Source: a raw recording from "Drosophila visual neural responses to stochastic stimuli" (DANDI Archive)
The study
The authors altered ion channel expression in single cell types of the fly's motion-detection circuit and asked how the timing of excitatory and inhibitory inputs relates to the speed tuning of motion detection. Mi1 is a medulla neuron that excites the direction-selective T4 cells.

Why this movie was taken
It is one of many recordings of Mi1 in control and manipulated flies viewing visual stimuli. This living female carries RNAi against the sodium channel para in Mi1. Mi1 expresses GCaMP6f, which brightens as calcium rises. One grey fluorescence panel shows part of the optic lobe; no structures are labelled and the scale is not recorded. The excerpt is raw frames 725-1504 of 11577, with 4 averaged per frame: 195 frames over 0-59.69 s, about 0.31 s apart, assuming 13 Hz (the series header says 3 Hz, taken to be an error). What was shown during it is not stored, so changes cannot be tied to a stimulus. Stripes or uniform flicker are probably stray stimulus light. Stored frames appear already motion-corrected; 190 raw frames shifted over 8 px were moved back, so black margins and jumps may appear. Smoothing is 1 px and contrast is fixed; brightness cannot be compared between movies.

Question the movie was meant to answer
How does calcium in Mi1 neurons vary over time during visual stimulation when para is targeted by RNAi?

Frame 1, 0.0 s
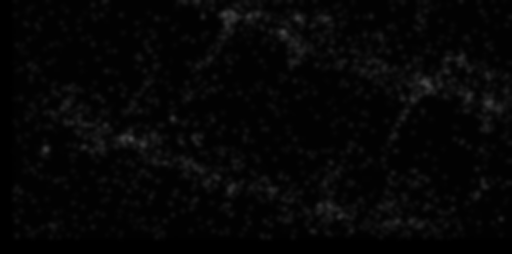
Mi1 neurons repeat once per column across the fly's medulla, each sending a thin neurite inward through arbors in layers M1, M5 and M9/10. From other work, light increments reduce glutamate release from L1, which helps relieve inhibition of Mi1, although GABA also contributes and Mi1 keeps its ON responses without its own GluClα receptors (PMC6845231). Mi1 then depolarises, calcium enters, and its terminals in M10 release acetylcholine onto T4 dendrites (PMC5435463), one of the timed inputs from which T4 computes motion direction. Mi1 signals largely in a graded way, but para sodium channels could amplify or sharpen its depolarisation. RNAi against para in Mi1 therefore probes how much the size and timing of its response depend on that current, although this excerpt alone, without a control or stimulus record, cannot settle that.

GCaMP6f shows Mi1 arbors as two patchy, roughly parallel bands, probably different medulla layers, joined by faint neurites, the clearest descending from a bright knot near one edge of the imaged map. The space between them is nearly dark, as expected where Mi1 has only thin processes and other cell types are unlabelled. Signal is weak in both bands, with slightly brighter clumps that are probably arbors of individual columns. This fits calcium near rest, but one frame cannot separate low calcium from low indicator expression, so it serves only as a starting reference.

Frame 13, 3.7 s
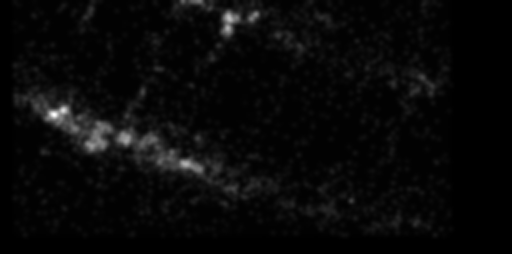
A contiguous group of Mi1 columns at the far side of the map, away from the knot seen at rest, has just let in calcium, while the knot's own column stays at rest. GCaMP6f was still near baseline in both bands at 3.4 s, then by 3.7 s rose sharply along the far stretch of the lower band, where separate bright clumps probably mark the arbors of individual columns, and in the upper band's far clump. That clump's neurite slants toward the active stretch, so arbors of the same columns probably rose together in two layers, as expected if depolarisation spreads along each Mi1 cell. The knot, its neurite and the lower arbors beneath them stay dim; the edge column beyond is cropped.

Because the medulla maps visual space, this patch probably reflects a local light increment disinhibiting Mi1, though no stimulus record confirms it. Stray light or tissue movement would hardly brighten matched arbors so selectively. The rise, largely within about 0.3 s, shows that Mi1 can still generate a calcium response despite para RNAi; the knockdown's extent is unknown.

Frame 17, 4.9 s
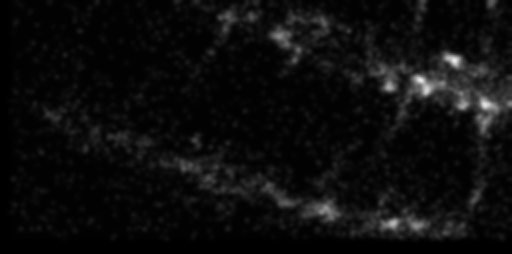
Calcium transients are now passing through the Mi1 columns in sequence, so the active group has travelled from the far side of the medulla map to the knot and the edge beyond it. From 3.7 to 4.9 s the GCaMP6f peak moves along both bands together: the far columns fade as the middle ones peak around 4.0-4.3 s, and the knot and edge columns peak around 4.3-4.6 s and are already declining. Neurites between the bands brighten with their own arbors, supporting whole-cell activation. The edge column was cropped until about 4.3 s, but its arbors brighten after coming into view.

This ordered sweep suggests a bright edge or bar moving through visual space, so the earlier "local light increment" is better read as its start. Spread between Mi1 cells is possible but less likely. Each column rises within about 0.3-0.6 s and largely falls within a second, either because a bar has passed or because Mi1 responds transiently; indicator decay lengthens the tail. T4 dendrites would then receive staggered excitation, the raw material for direction selectivity.

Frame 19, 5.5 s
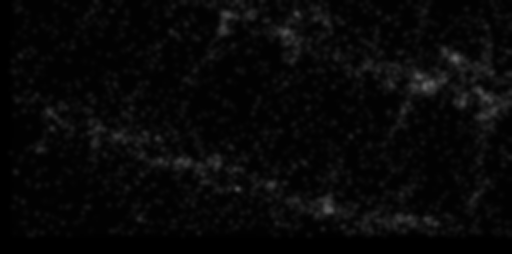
The last Mi1 columns reached by the sweep are now shutting down, and no new group follows them. GCaMP6f in their arbors falls steeply from 4.9 to 5.2 s and more slowly to 5.5 s, in both bands and in the connecting neurites, so calcium is declining throughout the imaged parts of these cells. The stimulus feature has probably left the part of visual space served by these columns. As light falls, renewed L1 glutamate release would again inhibit Mi1, closing its voltage-gated calcium channels while pumps and exchangers clear the calcium; an intrinsically transient response would look similar.

The drop over about 0.3 s approaches GCaMP6f's own decay time, so calcium may fall faster than shown. The remaining glow in the bright knot and nearby arbors could be residual calcium or denser indicator. With para RNAi, Mi1 thus still ends its response promptly, though whether this differs from normal is unknown without controls.

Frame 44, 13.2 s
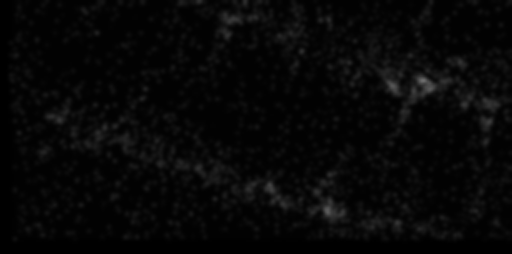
Mi1 columns settled back to rest for several seconds, and the knot's column now carries a modest calcium rise. GCaMP6f in the bright knot and its neighbours fell further between 5.5 and 6.8 s, then stayed low in both bands through 10.8 s with only small flicker. The glow left at 5.5 s was therefore partly residual calcium, while the knot's faint persistence suggests it also holds more indicator. With no strong transient in between, these cells show little spontaneous activity at this sensitivity, as expected if tonic inhibition, probably from L1, holds Mi1 down.

From about 12.0-12.3 s the knot and a lower-band clump near its neurite are slightly brighter. At 13.2 s the knot, the clump beside it, the descending neurite and two clumps in the lower band are all raised, while much of the medulla map stays dim. That pairing across layers favours weak calcium entry in a few cells, perhaps renewed disinhibition. Unlike the first sweep, which began at the far side, it is confined to columns near the edge and has not advanced. The rise is small, so a shift in focal depth remains possible.

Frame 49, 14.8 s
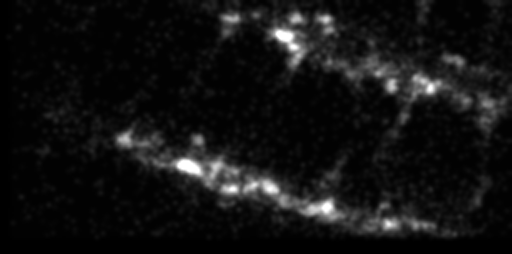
A second wave of calcium is now crossing the Mi1 columns, in the opposite direction to the first. The modest rise at 13.2 s faded by 13.5-13.8 s, so it was not this wave's onset; it may have been a weak separate response or a focal shift. GCaMP6f first rises clearly at 14.2 s in the knot's columns and those beyond it at the edge, in both bands, where the first sweep ended. These columns are brighter by 14.5 s as the lower-band response extends inward. By 14.8 s it has reached a new cluster in each band, while the knot and edge arbors already dim.

The new clusters are offset along the same slant as the knot's neurite, so they probably belong to the same cells. The reversal suggests a bright feature moving the other way and relieving inhibition column by column; shared flicker would raise all columns together, and a fixed pacemaker or one-way spread between cells would not reverse. Early columns dim within about 0.3 s of their brightest frame, so despite para RNAi, Mi1 again produces brief, staggered responses. The outermost columns ahead, where the first sweep began, remain dim.

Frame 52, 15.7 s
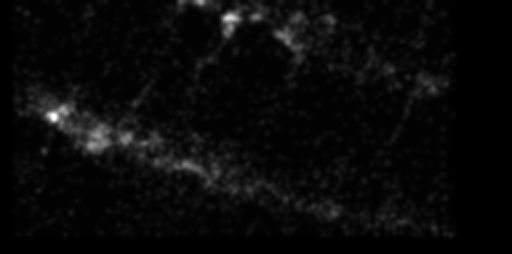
The second wave has run through to the outermost Mi1 columns on the far side of the map and is now shutting down. GCaMP6f peaks at 15.1 s in the next arbor cluster of each band, and the outermost lower-band columns, nearly silent at 14.8 s, peak around 15.4 s. Thin neurites between the bands light up with these columns, so depolarisation again probably engages whole cells. By 15.7 s every arbor has dimmed, the last-reached ones staying brightest; a slight focal shift could exaggerate this shared drop.

Activation takes about 1 s to cross from the edge to the far side, close to the first sweep's pace, but it runs over the same columns in reverse order: the columns that fired first in the first sweep fire last here. Features moving in opposite directions along a similar path explain this better than spontaneous activity. Each column's excitation of T4 would again be brief, but its order is reversed, the difference T4 must detect. Under para RNAi, Mi1 can thus respond again about 10 s later, although effects of the knockdown on timing remain untestable here.

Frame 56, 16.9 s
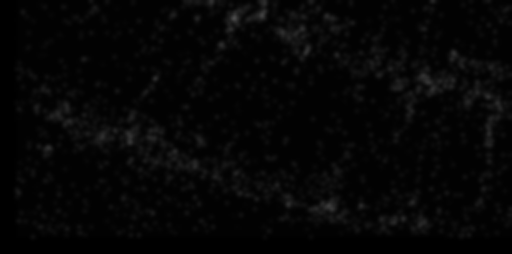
The Mi1 columns have cleared their calcium and returned to rest, ending the second wave. GCaMP6f falls most in the columns reached last, whose outermost clump loses much of its brightness by 16.0 s, is faint by 16.3 s and is near the resting level by 16.6 s. The knot's arbors, which fired first, had less left to lose. Because the connecting neurites stay faintly visible, the imaged plane probably still contains the same cells, so real calcium removal explains the fall better than the focal shift I raised at 15.7 s.

Calcium extrusion with little new entry fits restored inhibition, or a response that ends by itself, and the indicator's off-rate sets part of this tail. At 16.9 s, columns beyond the knot and their neurite become clearer as the view shifts, so their faint glow cannot be read as a new response. Under para RNAi, Mi1 again resets within about a second, leaving little residual calcium to blur a later response.

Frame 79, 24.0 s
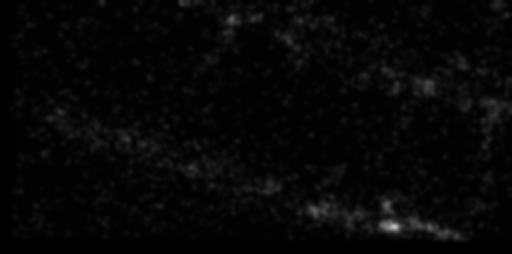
A third calcium response is starting in the Mi1 columns, after several seconds near rest. GCaMP6f stayed low in both bands; the knot and edge arbors glowed slightly at 22.8-23.4 s but faded by 23.7 s, so the clear calcium rise came within one sampling interval before 24.0 s. The rise is concentrated in adjacent clumps along the edge stretch of the lower band, near where the second wave began and the first ended, while columns toward the far side remain dim.

Recurrence about 10 s after each previous onset strengthens the case for a repeating stimulus over spontaneous activity, and the starting place suggests entry from the edge side again, although an ordered advance has not yet appeared.

Unlike the earlier waves, the lower arbors are far brighter than the upper ones: the knot is only slightly raised, and the edge arbors above and their neurite are no brighter than at 22.8 s. Calcium may enter the lower arbors first or more strongly, the active cells' upper arbors may lie outside the focal plane, or the two bands may sample slightly different columns. Under para RNAi, Mi1 can still respond on this third occasion.

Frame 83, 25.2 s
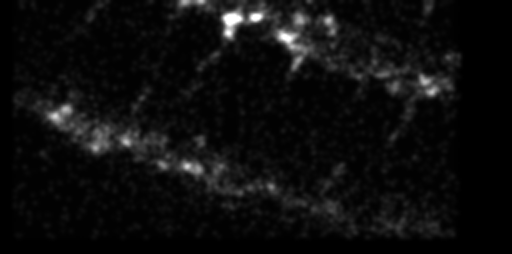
The third response has become a full wave that has crossed the Mi1 columns, and its last members are now decaying. GCaMP6f rises along the lower band from the edge stretch at 24.0 s to its middle at 24.3 s and nearly throughout by 24.6 s. The knot's arbors peak around 24.6-24.9 s and the far upper clumps around 24.9 s, still bright at 25.2 s. The edge columns had faded by 24.9 s, before cropping hid them.

This edge-to-far advance matches the second wave and is opposite to the first, which supports a moving feature that can travel either way. It crosses in about 0.7-0.9 s, with more columns active together than before, perhaps because the feature is faster or broader.

Following the neurites' slant, lower arbors brighten about 0.3 s before their upper partners in several columns, a lag not seen consistently in the first two waves. Lower arbors could respond first through local differences in calcium entry or clearance, but a fixed property of the cell should appear in every wave. Alternatively, the imaged bands may belong to slightly different columns, so a feature crossing along another axis would reach one band first. Strong responses thus persist under para RNAi.

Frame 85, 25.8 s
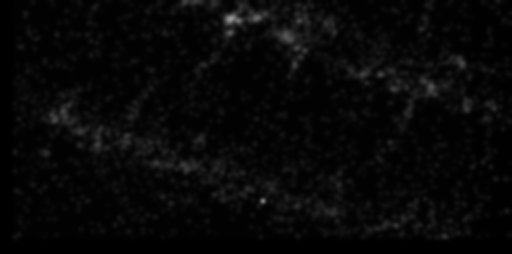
The Mi1 columns are clearing their calcium, and the third wave ends without a new group joining. GCaMP6f drops steeply by 25.5 s in the far upper clumps, which peaked last, and in the lower arbors, then fades further by 25.8 s to a weak glow in both bands. The thin neurites remain faintly traceable, so loss of focus is unlikely to explain most of the fall. The edge columns that started the wave are back in view at 25.8 s and are dim, consistent with their having already reset.

Columns dim almost together, although they were activated in order. The broad overlap noted earlier may explain this, and indicator decay blurs offset differences at this sampling. Calcium entry has probably stopped as L1 inhibition returns or the response ends by itself.

The far upper clumps keep slightly more signal than the lower arbors, but they were brighter beforehand, so this adds little to the suggested layer difference. Despite para RNAi, even this broader response ends within about 0.6 s.

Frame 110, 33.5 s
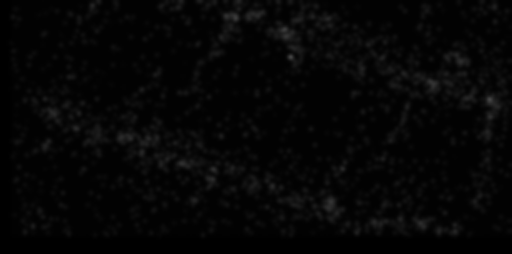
The Mi1 columns finish clearing calcium and then rest for about six seconds. GCaMP6f in the far upper clumps, the last to peak in the third wave, falls from its 25.8 s glow to a low level by 27.1 s, and both bands then stay dim through 33.5 s. The glow at 25.8 s was therefore partly residual calcium, as after the first wave. The edge column's upper arbor and neurite become traceable at times from 28.3 s, but their arbors in the lower band do not brighten in step, so flicker or a small change in focal plane explains this better than calcium entry.

Silence after each wave suggests that Mi1 stays inhibited, probably in part by tonic L1 glutamate, until the stimulus returns, and that targeting para does not leave these cells visibly overactive at rest. Earlier onsets were roughly 10 s apart, so a repeating stimulus would be due at about 34 s. Because the waves so far have entered from both sides, one from the far side and two from the edge, the side of the next entry cannot be predicted.

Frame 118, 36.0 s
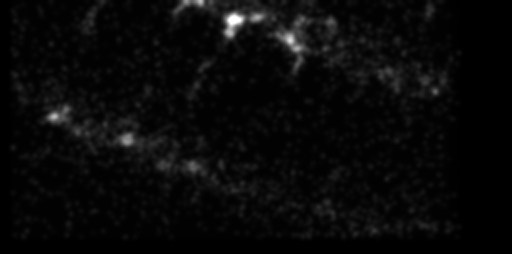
A new group of Mi1 columns has just let in calcium at the far side of the map, where the first wave began and the second and third ended. GCaMP6f is still low in both bands at 35.7 s, then by 36.0 s jumps in the far upper clumps, in short stretches of their neurites and in separate lower-band clumps. Along the neurites' slant these probably pair as arbors of the same cells, so both layers rose within one sampling interval. The upper clumps are already much brighter than the lower ones, whereas the lower arbors led the third wave and both rose about equally at the first wave's start, so no fixed lead by one layer is supported.

The knot glowed slightly around 34.5-35.4 s but faded by 35.7 s, too weakly to count as the response due near 34 s. The knot and imaged lower arbors beneath it stay dim; the edge column's upper arbor is cropped. The stimulus has therefore probably entered from the far side, as in the first wave, though no advance yet shows its direction. Despite para RNAi, Mi1 onset remains fast.

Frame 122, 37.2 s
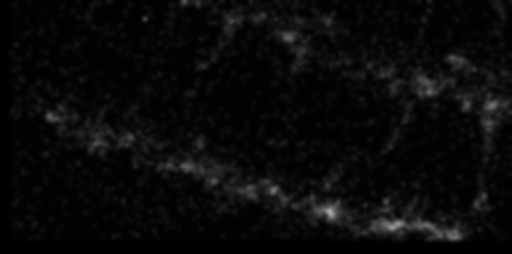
The Mi1 columns have carried a fourth calcium wave from the far side of the map to the edge, the direction of the first wave and opposite to the second and third, and it is now ending. From the far-side start at 36.0 s, GCaMP6f spreads by 36.3 s through the middle of the lower band and into the knot. The knot and edge column peak at 36.6 s, when the edge stretch of the lower band first lights up strongly. By 36.9 s the far columns have largely faded while the edge ones persist, and by 37.2 s only weak residual signal remains, strongest at that edge.

This probably reflects a bright feature moving from the far side again, faster or broader, crossing in about 0.6 s. The return to the first order again argues against a fixed internal pacemaker or one-way spread between cells, and T4 would receive the same Mi1 inputs in reversed order.

Across the map the lower arbors now brighten about 0.2 s after their upper partners, the opposite of the third wave, so a built-in lead by lower arbors is unlikely. If the two bands sample slightly different columns, features crossing along another axis in opposite senses would give these opposite lags.

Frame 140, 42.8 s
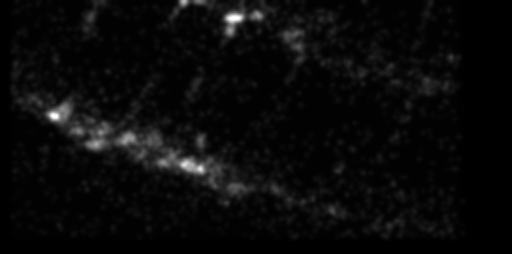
The Mi1 columns on the far side of the map have let in calcium for a fifth time, after about four seconds of rest. The residual GCaMP6f signal of the fourth wave is gone by 38.2 s, including in the edge arbors that fired last, and both bands stay low to about 42.2-42.5 s. By 42.8 s the far upper clumps and a long run of lower-band arbors, from the far end to the middle, are bright. The signal grades off toward the knot, which is still dim, while the edge columns are cropped.

This resembles the starts of the first and fourth waves, and most closely the first, in which both bands also rose together, so the stimulus has probably re-entered from the far side. A wave ending there is less likely because the knot shows no clear afterglow, but the direction is not yet proven. Onset comes only 6-7 s after the previous one, so my roughly 10 s rhythm does not hold; arrival could vary with a feature's speed and path. Under para RNAi, Mi1 still responds strongly after this shorter rest.

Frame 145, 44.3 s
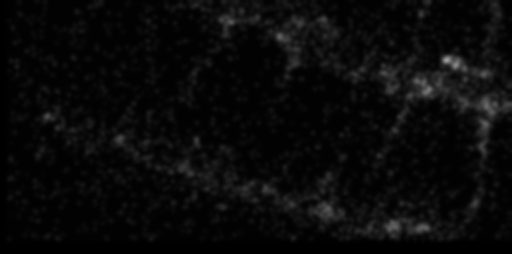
The Mi1 columns have carried the fifth wave from the far side to the edge, confirming the direction I left open at 42.8 s, and are now shutting down. GCaMP6f in the far upper clumps and the middle of the lower band is strongest around 43.1-43.4 s. The knot brightens strongly by 43.4 s, and the edge column with its neurite peaks at 43.7 s, as the far columns fade. By 44.3 s the far arbors are dim and the knot and edge arbors keep a fading glow.

Three waves have now run this way and two the other, which makes moving features of both directions more convincing than chance firing. Crossing takes about 0.9 s, slower than the fourth wave. The knot and edge column brighten in step with the lower arbors their neurites point to, so whole-cell depolarisation fits, and a consistent lead by either layer gains no support.

A clump just outside the knot stays bright to 44.0 s while the knot dims. It also outlasted the knot in the first wave but faded before it in the second, so it probably belongs to a column further toward the edge rather than to an arbor that clears calcium slowly. Despite para RNAi, most columns again reset within about a second.

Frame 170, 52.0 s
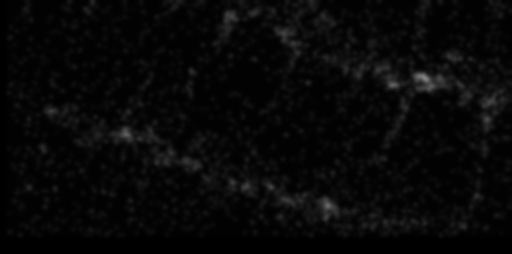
The Mi1 columns clear the fifth wave's calcium and rest for about five seconds, and the knot's column then shows a modest new rise. By 45.5 s GCaMP6f has dropped in both bands, and the clump outside the knot, bright at 44.3 s but then cropped, is near background once back in view at 46.8 s. Its late brightness was therefore mostly calcium, not dense indicator. Both bands stay low through 50.8 s, again consistent with Mi1 held inhibited between stimuli.

At 52.0 s the knot, its inward neighbour, the knot's neurite and the lower-band clump it points toward are brighter together, a pairing that suggests calcium entry in the same cells. However, the edge stretch of the lower band is dim and the far clumps are hardly raised, so no direction can be read. Similar small rises near 13 and 34.5 s faded without spreading, and a focal shift could do the same, so I would not yet call this a sixth wave.

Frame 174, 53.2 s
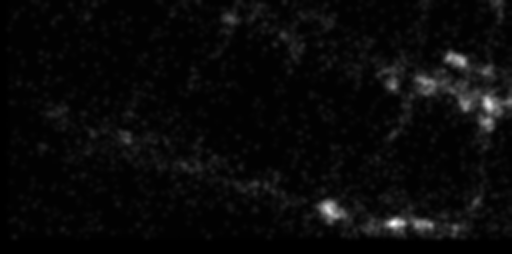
The Mi1 columns at the knot and the edge have started a sixth calcium response, at the end of the map where the second and third waves began. GCaMP6f is dim at 52.9 s, then within one sampling interval jumps in the edge column's upper arbor, the knot, a clump outside it, and lower-band clumps from the knot's partner to the edge stretch. Both layers rise in the same interval, so any lead by one is unresolved. The far columns stay dim, so a bright feature has probably entered from the edge side, though no advance yet shows it.

The modest rise at 52.0 s faded by 52.6-52.9 s, so it was not this response's onset. Similar small rises began about 1-2 s before the second, third and fourth waves, the third time very weakly, whichever side the wave entered from; none is clear before the first or fifth. They might be weak responses to a preceding brightness change, but focal shifts remain possible. Despite para RNAi, Mi1 still switches on within about 0.3 s.

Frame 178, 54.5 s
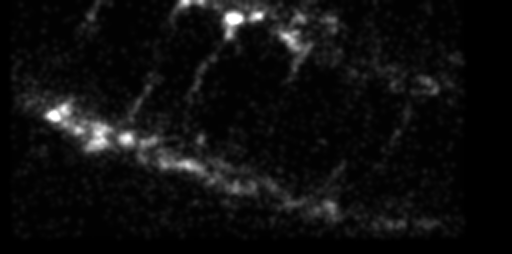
The Mi1 columns have carried the sixth wave from the edge to the far side, confirming the direction left open at 53.2 s, and the last-reached cells are still active. GCaMP6f peaks in the knot, its neurite and its lower partner at 53.5 s, then spreads through the middle of both bands by 53.8 s and reaches the far end of the lower band at 54.2 s. By 54.5 s the knot and edge stretch have faded, while the outermost arbors stay bright.

A bright feature has probably crossed again from the edge side, as in the second and third waves and after two waves the other way. Activation takes about 1 s, close to the first two waves.

Successive neurites light up with the arbors they appear to join, and the knot and its lower partner peak together, again favouring whole-cell depolarisation over a consistent lead by one layer. Despite para RNAi, Mi1 still gives T4 ordered, overlapping excitation after repeated responses.

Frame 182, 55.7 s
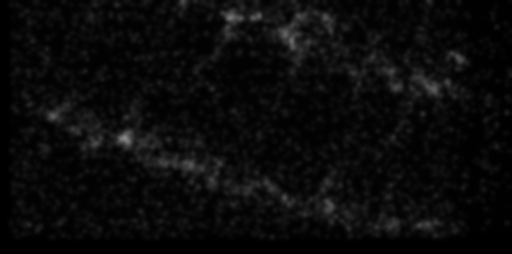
The sixth wave ends, but its decay is interrupted by a second, weaker calcium rise that engages Mi1 columns across most of the map almost together. From 54.5 s GCaMP6f falls in the outermost far arbors of the lower band, the last reached. Meanwhile the lower edge stretch and the knot's lower partner brighten again at 54.8 s, and by 55.1 s the knot, its neurite, the edge column and the middle clumps of both bands have all risen, the knot to a bit under half its peak in the wave. Farther out, one lower clump holds a plateau from 54.5 s to about 55.4 s instead of falling. Most arbors have faded considerably by 55.7 s, though that clump still stands out.

This rise does not travel like the six waves: it appears within about 0.3 s from the edge to the middle. The background in areas without arbors also steps up around 54.8 s and stays raised, probably stray stimulus light. The step is far smaller than the arbors' rise, so it does not explain it, but the coincidence suggests a wide-field brightness increase exciting many columns at once. The calcium falls while the background remains high, so under para RNAi this Mi1 response appears transient, if the stray light does report what these columns saw. Decay from the wave hides any rise in the outermost columns.

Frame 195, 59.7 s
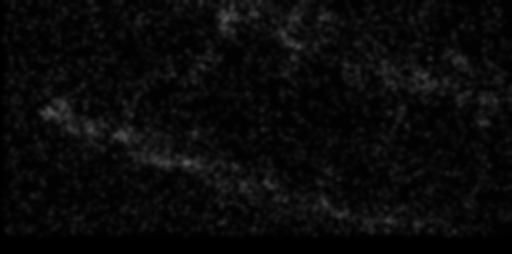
The Mi1 columns finish clearing the calcium left by the sixth wave and the broad rise that followed, and then rest, with no further wave before the excerpt ends. GCaMP6f fades in both bands to a low level by 57.8 s. The lower clump that stood out at 55.7 s is still visible at 56.9 s, weakens by 57.8-58.5 s and is modestly visible again later, so both slower clearance and denser indicator may contribute. The edge column's neurite shows at 56.3 and 58.5 s without a matching rise in the lower arbors, which suggests focus or flicker. The background stays raised, probably by stray light, so faint glow is a poorer guide to resting calcium than earlier. At 59.7 s the far lower arbors look slightly brighter but their upper partners do not clearly follow, so I would not call this a new onset.

Across the minute, Mi1 under para RNAi stays quiet between six brief, ordered waves, three in each direction, probably driven by moving features, and shows one weaker, near-simultaneous rise. Para RNAi thus leaves Mi1 responsive, but whether it changes response size or timing needs controls and the stimulus record.

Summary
Mi1 neurons repeat column by column across the medulla, linking arbors in several layers and exciting T4. From other work, a light increment reduces L1 glutamate release and, with GABAergic pathways, gives Mi1 its ON response (PMC6845231), so that calcium enters. Here, Mi1 carrying para RNAi rested at low GCaMP6f signal between six brief calcium waves, three in each direction. Waves from about 3.7, 36.0 and 42.8 s began at the far side and ran to the knot and edge columns; at 44.3 s the edge neurite still glows as the rest fade. Waves from 14.2, 24.0 and 53.2 s began at the knot and edge and ran to the far side; at 14.8 s the middle columns are active in both bands while the outermost are still dim. Activation crossed the imaged columns in roughly 0.6-1.1 s, and most columns stayed above half height for only 0.6-0.9 s. Moving bright features probably drove these waves, giving T4 staggered excitation whose order reversed with the sweep. A weaker rise at 54.8-55.1 s engaged most of the map nearly at once as the background brightened. No wave followed by 59.7 s.

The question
The movie answers this partly. It shows clearly that Mi1 calcium under para RNAi is low at 0.0 s and between waves, rises within about 0.3-0.6 s, and returns near rest within about a second or slightly longer (3.4-5.5, 14.2-16.9, 24.0-25.8, 36.0-37.2 and 42.8-44.6 s); after the wave from 53.2 s, the broad second rise delays the return to about 57 s. Responses recur through the minute, in an order that depends on column position and reverses between waves. The moving-stimulus explanation is an inference, because no stimulus record exists. The movie cannot show what para does: there is no matched control, knockdown strength is unknown, and 0.31 s averaging plus GCaMP6f kinetics hide small changes in timing. Persisting responses do not prove para is dispensable.

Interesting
1. Connecting neurites brighten with arbors in both layers (14.8, 43.7, 53.5 s), so depolarisation may engage whole Mi1 cells despite para RNAi. Yet lower arbors led their upper partners by about 0.3 s in the wave from 24.0 s and lagged by about 0.2 s in the wave from 36.0 s, with smaller, less consistent offsets in the others. A fixed layer difference would not change sign; the bands may sample slightly different columns, so that features on another axis reach one band first. Confidence is moderate, since pairing follows neurite slant only. Test with sparse labelling, faster imaging and a recorded stimulus direction.

2. The rise at 54.8-55.1 s appeared almost together from the edge to the middle of both bands and then fell while the background stayed bright. It may be a transient response to a wide-field brightness increase. Confidence is moderate that calcium rose, low for the cause, because the background is only probably stray stimulus light. Test with full-field steps and a co-expressed calcium-insensitive marker.

3. Small, non-spreading rises around the knot came near 12-13, 34.5-35.4 and 51-52.3 s, and very weakly near 23 s, beginning about 1-2 s before waves that entered from either side; none is clear before the waves from 3.7 and 42.8 s. They could be weak responses to brightness changes outside or around the main feature. Confidence is low; focus or flicker could explain them. Test by aligning many trials to a recorded stimulus, including blank trials.

